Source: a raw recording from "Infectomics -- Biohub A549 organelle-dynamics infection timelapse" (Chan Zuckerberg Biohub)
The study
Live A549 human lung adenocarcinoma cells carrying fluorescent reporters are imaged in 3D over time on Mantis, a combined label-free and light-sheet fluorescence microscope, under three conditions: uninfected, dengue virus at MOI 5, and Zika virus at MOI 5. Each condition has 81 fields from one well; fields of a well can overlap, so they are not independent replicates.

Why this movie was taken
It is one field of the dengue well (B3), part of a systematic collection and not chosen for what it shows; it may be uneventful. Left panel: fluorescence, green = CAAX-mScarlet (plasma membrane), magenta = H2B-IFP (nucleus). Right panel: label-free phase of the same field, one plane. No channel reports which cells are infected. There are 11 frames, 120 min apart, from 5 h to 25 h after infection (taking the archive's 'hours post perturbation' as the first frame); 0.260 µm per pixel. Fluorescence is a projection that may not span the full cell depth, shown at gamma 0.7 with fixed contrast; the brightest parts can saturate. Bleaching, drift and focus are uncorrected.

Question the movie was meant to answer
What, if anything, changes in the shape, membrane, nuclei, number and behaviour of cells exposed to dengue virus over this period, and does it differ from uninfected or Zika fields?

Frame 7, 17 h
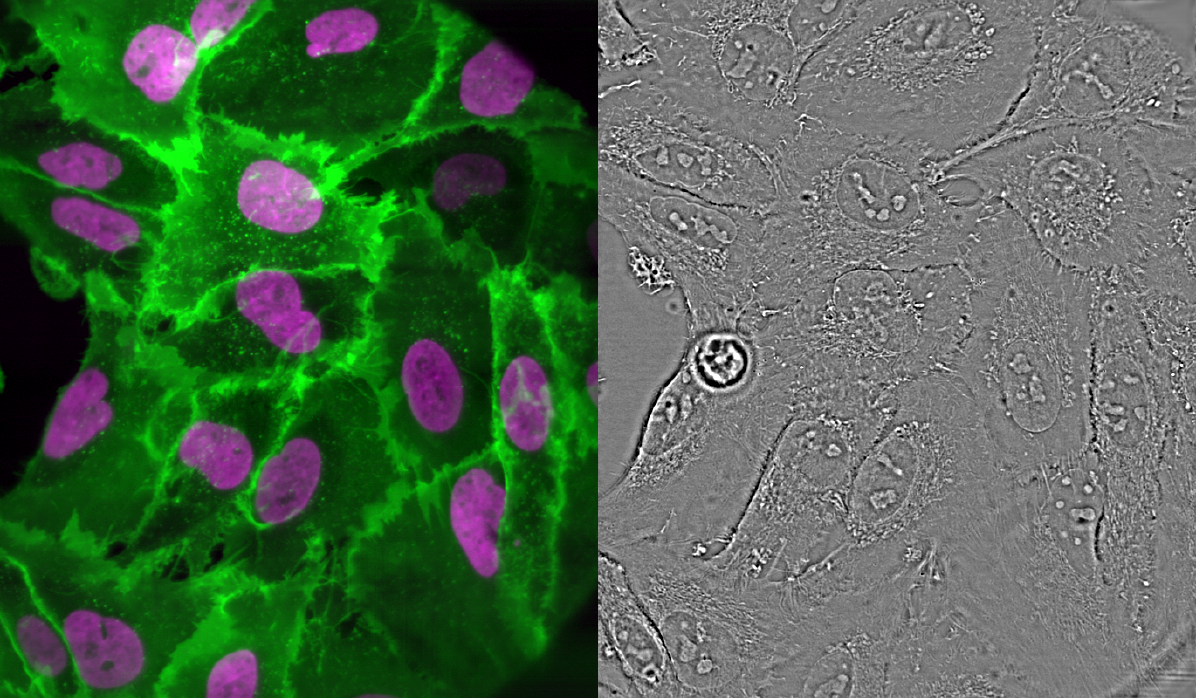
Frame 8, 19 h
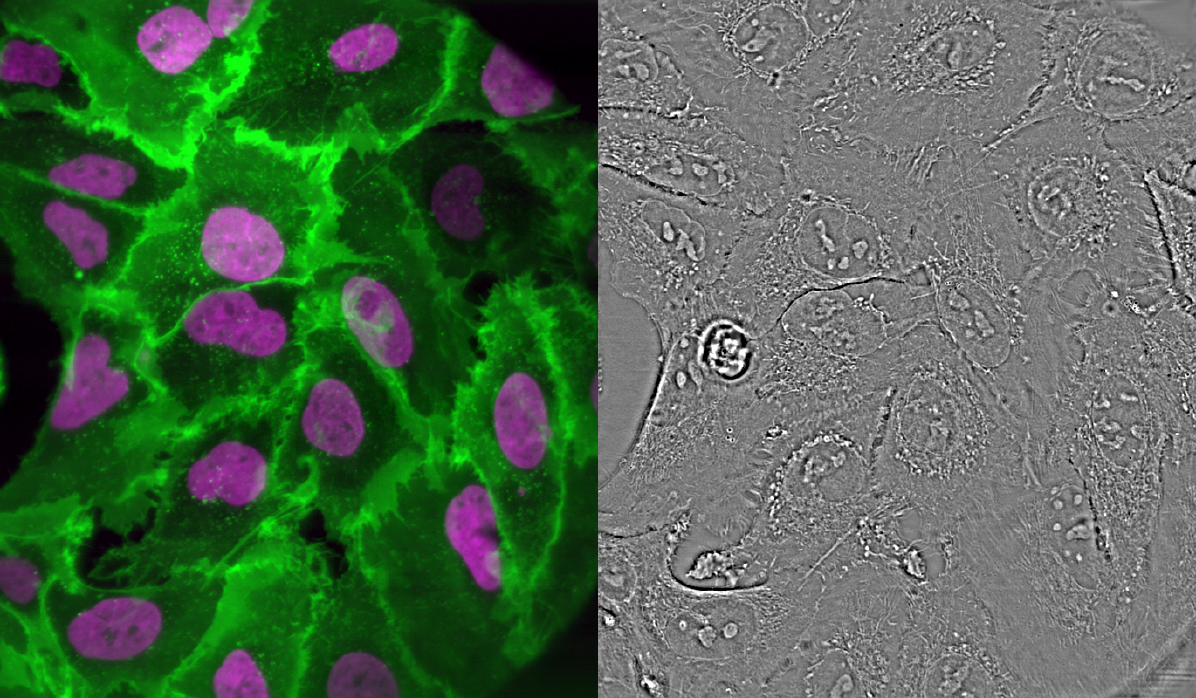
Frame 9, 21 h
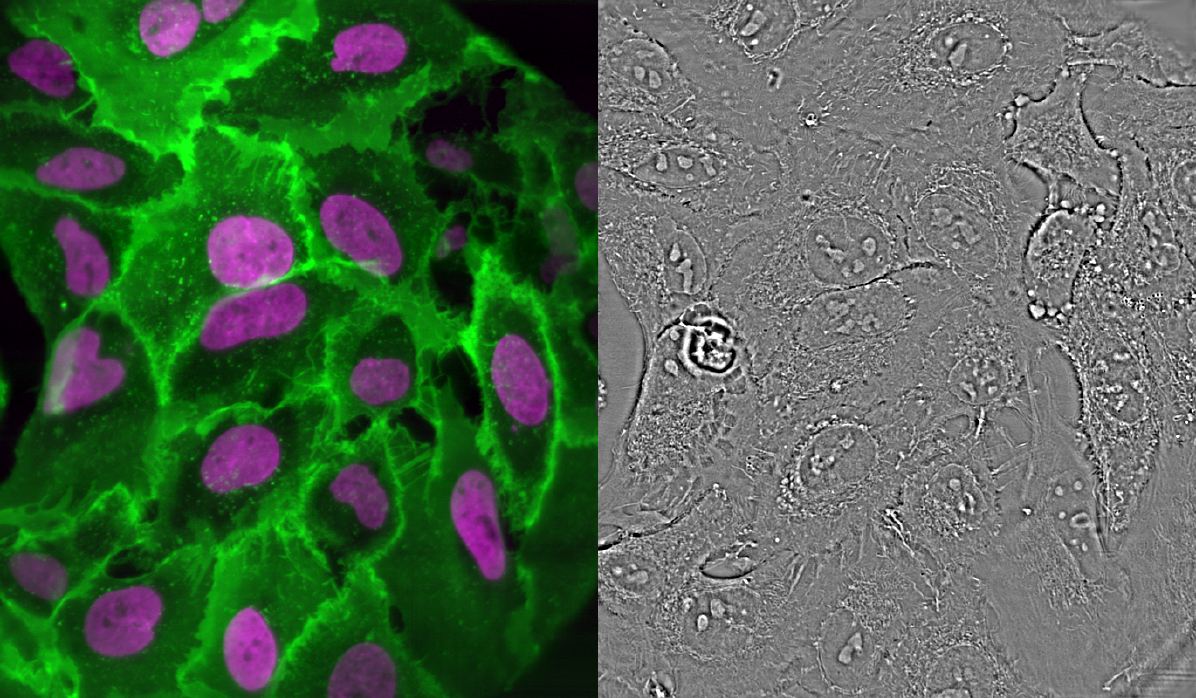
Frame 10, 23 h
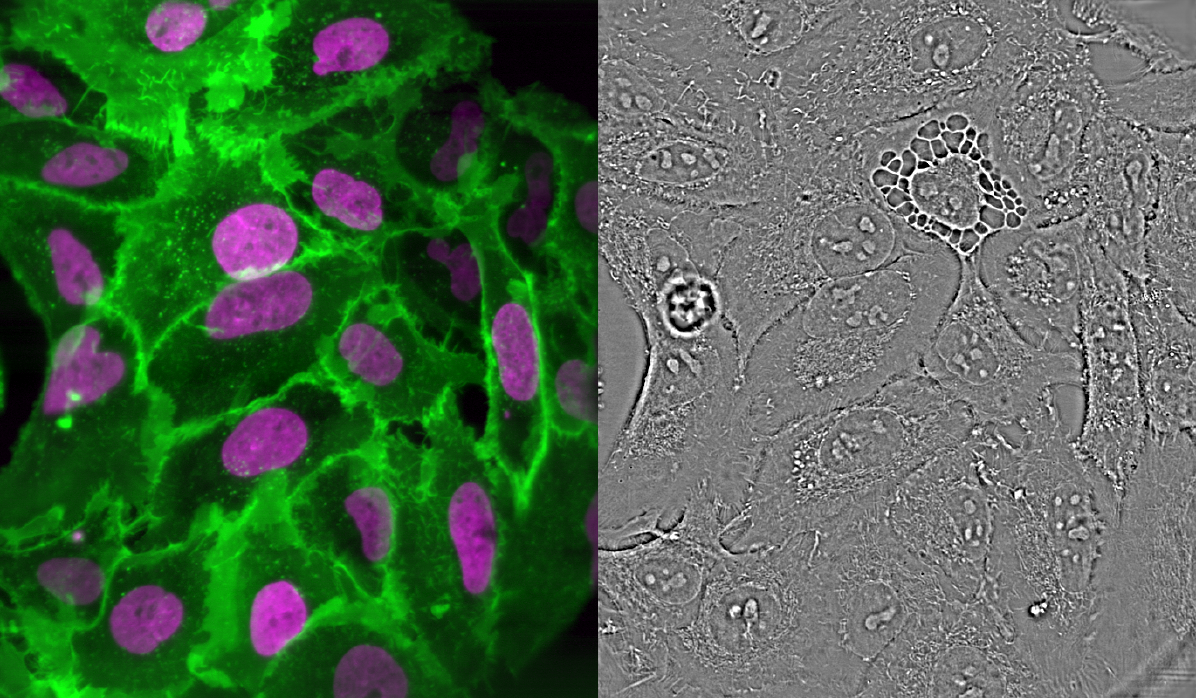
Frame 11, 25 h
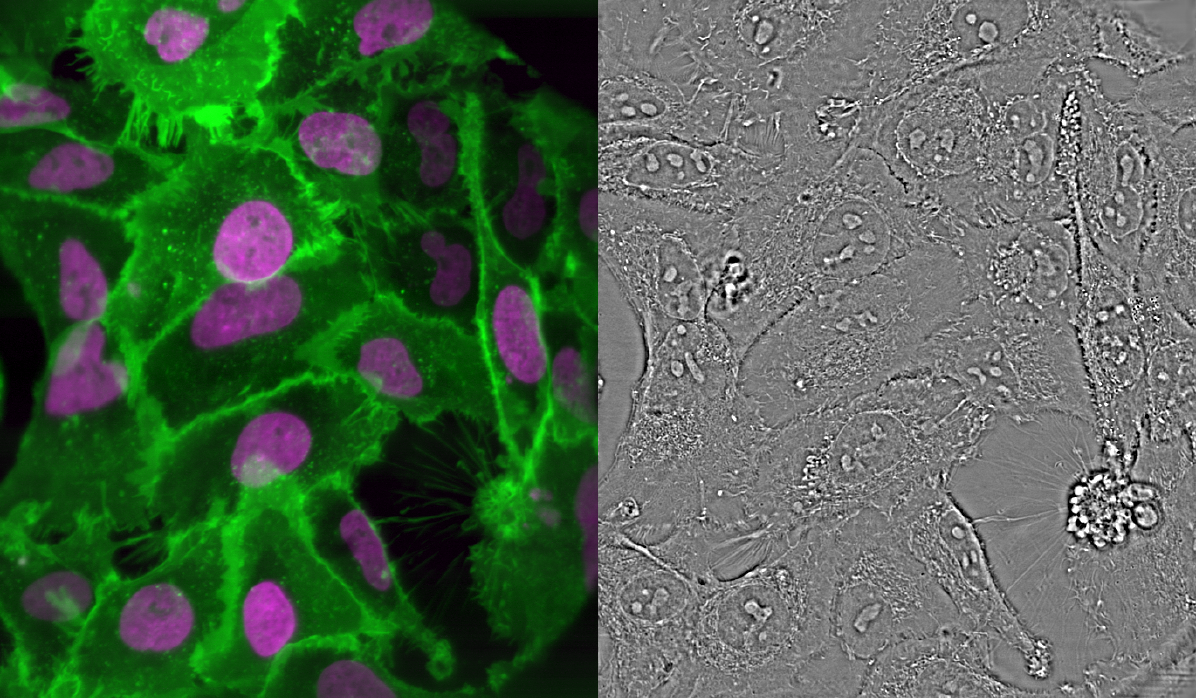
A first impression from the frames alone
Massive cytoplasmic vacuolation that appears and apparently resolves within about four hours, with reversible nuclear shrinkage. Seen: granular vacuole-free cytoplasm at 21 h, tightly packed clear vacuoles ringing a smaller, creased nucleus at 23 h, and at 25 h a smooth, larger nucleus with nearly matching total H2B in vacuole-free cytoplasm close by. Known: Zika-type ER vacuolation is described as part of a fatal paraptosis-like programme. Inference: a reversible event fits transient swelling of macropinosomes or endolysosomes, or osmotic water transfer into vacuoles, better than death. The nucleus may shrink because vacuoles squeeze it or the cell loses spread area. Identity across the two-hour gap rests on position and H2B content.

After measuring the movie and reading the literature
One cell fills with vacuoles, then recovers
In one lung-cancer cell from a dengue-exposed culture, clear compartments ringed the nucleus in one picture and were gone in the next, two hours later, while its nucleus shrank by about 30% and grew back; whether the virus caused this was not tested and cannot be told from one cell.

Three tests that the larger claim needs could not be run: whether this cell is infected, which organelle swelled, and what happened between frames. What follows is one cell, in one of three dengue fields.

Between 21 and 25 h after dengue exposure this A549 cell passes through a dramatic state. At 21 h it has granular cytoplasm around a large oval nucleus. At 23 h clear compartments a few micrometres wide ring the nucleus. At 25 h the best-matching nucleus sits in ordinary cytoplasm. A detector finds 19 closed lumens in that frame and 0-2 in all other frames of the movie; no other frame of six movies has a comparable cluster.

The nucleus shows the episode in a separate channel. Its projected area falls from 316 to 222 um2 and returns to 293, while total H2B stays within 13%. The loss is the largest among 116 links; the regain alone lies inside the ordinary range. This fits reshaping or compression, not chromatin loss. Matching makes replacement by another cell unlikely, but the last step is long, 15 um, and H2B content helped choose the match.

Projection alone does not explain it: the foam is in an unprojected phase plane that cuts this nucleus at all three times. But one plane may miss compartments above or below, and projected nuclear area can change if a nucleus tilts or rounds.

What are the compartments? Reversible vacuoles in the literature are often swollen endolysosomes, the leading but untested reading. CAAX does not mark their walls. ER dilation and mechanical inward blebs remain serious rivals; a neighbour appears to have divided shortly before, although its H2B totals do not add up.

Is it viral? Undecided, and the counts do not favour it: foam in one of three dengue fields, none of two uninfected and none of one Zika. The Zika field has a related picture at the same hours, with fewer, scalloped compartments that persist for three frames. That resembles known Zika vacuolation and keeps a flavivirus link possible.

The first reader's observation holds. The doubt about a fatal programme holds for this cell up to 25 h only; the proposed mechanism is open. Transient vacuolation in virus-exposed epithelial cells is known for BK polyomavirus, so this is a new case of a known kind. I found no tracked recovery in a dengue-exposed epithelial cell, but the search covers titles and abstracts. Scoring foam in all 243 fields, then imaging at minutes resolution with dextran, an ER marker and an infection stain, would decide it.

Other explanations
1. ER dilation of the Zika paraptosis type (about 25%). For: flavivirus, late hours, persisting compartments in the Zika field. Against: that programme is reported to end in death, and this cell looks ordinary 2 h later; partial, reversible ER dilation is not excluded.
2. Mechanical (about 20%): inward blebs or basal pockets of medium made as the cell retracts, or crowding. For: concave edges and a tether; the adjacent dim cell seems to divide between 19 and 21 h; giant vacuoles grow and collapse in minutes in a published model. Against: foam surrounds the whole nucleus; CAAX does not outline lumens. The division is read from shape; its H2B totals are not conserved (280, then 127+71, then 214+209).
3. Other or mixed, including osmotic or chloride disturbance (about 10%). For: reversible in isotonic medium. Against: one cell only, so not a well-wide change.
Separately, against the observation itself:
4. Cell replacement between frames (about 10%). Against: matching of most neighbours and similar H2B. For: 58 px step and the gap.
5. Single phase plane, focus or reconstruction (about 4%): foam might have lain outside the plane at 21 and 25 h. Against: nuclear outline and nucleoli of this cell are in view at 21, 23 and 25 h, its neighbours look ordinary, and the nucleus changes in the other channel.
6. Apoptosis. Against: blebbing dead cells look different and the tracked nucleus recovers.

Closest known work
Nearest, opened: PMC11581322 (passages): BK polyomavirus vacuoles in human kidney tubule cells are transient, endolysosomal and in only a fraction of infected cells; some vacuolated cells died. Same: transient vacuolation in a minority of virus-exposed epithelial cells. Differs: another virus, far higher dose, resolution over about a day. Left as new: one tracked A549 cell in a dengue well going in and out within four hours with a nuclear area dip.
PMC5342458 (passages opened): review; vacuolation is transient or irreversible, the transient form tied to osmotic swelling of organelles.
PMC11599563 (passages opened): hypotonic or low-chloride vacuoles, mostly LAMP-1 positive, fade in isotonic medium. Differs: imposed stress, no virus.
PMC6971992 (passages opened) and PMC7508361 (passages opened): Zika ER-derived vacuoles and paraptosis-like death, citing Monel et al. 2017 EMBO J (PMC5470047, not opened). Differs: Zika, fatal, no recovery in the passages read.
PMC8121593 (abstract only): dengue exposure vacuolates monocytic phagocytes ex vivo, with TNF. Differs: cell type, no tracked recovery in the abstract.
PMC9944300 (passages opened): inverse-bleb giant vacuoles; theory for pressurised endothelium.

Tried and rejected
CAAX enrichment at lumen walls against a shift null: none. No positive control was run for this test, so it fails to support, rather than excludes, a plasma-membrane origin. Whole-frame artefact: frame 10 phase mean is in line and its spread (33.6) only slightly above frames 9 and 11 (31.5, 32.7). Repeat by detector and eye: no second foam. The detector largely misses the open, scalloped Zika compartments seen by eye, so its zeros apply to closed foam only; several of its isolated hits recur at the same pixels in different movies and are fixed spots. Other nuclear area changes of 30% or more include newly divided or dim, lobed nuclei and possible segmentation errors; not pursued. Could not be run: infection status, organelle markers, denser time points, other phase planes, the remaining 75 or more fields per condition.

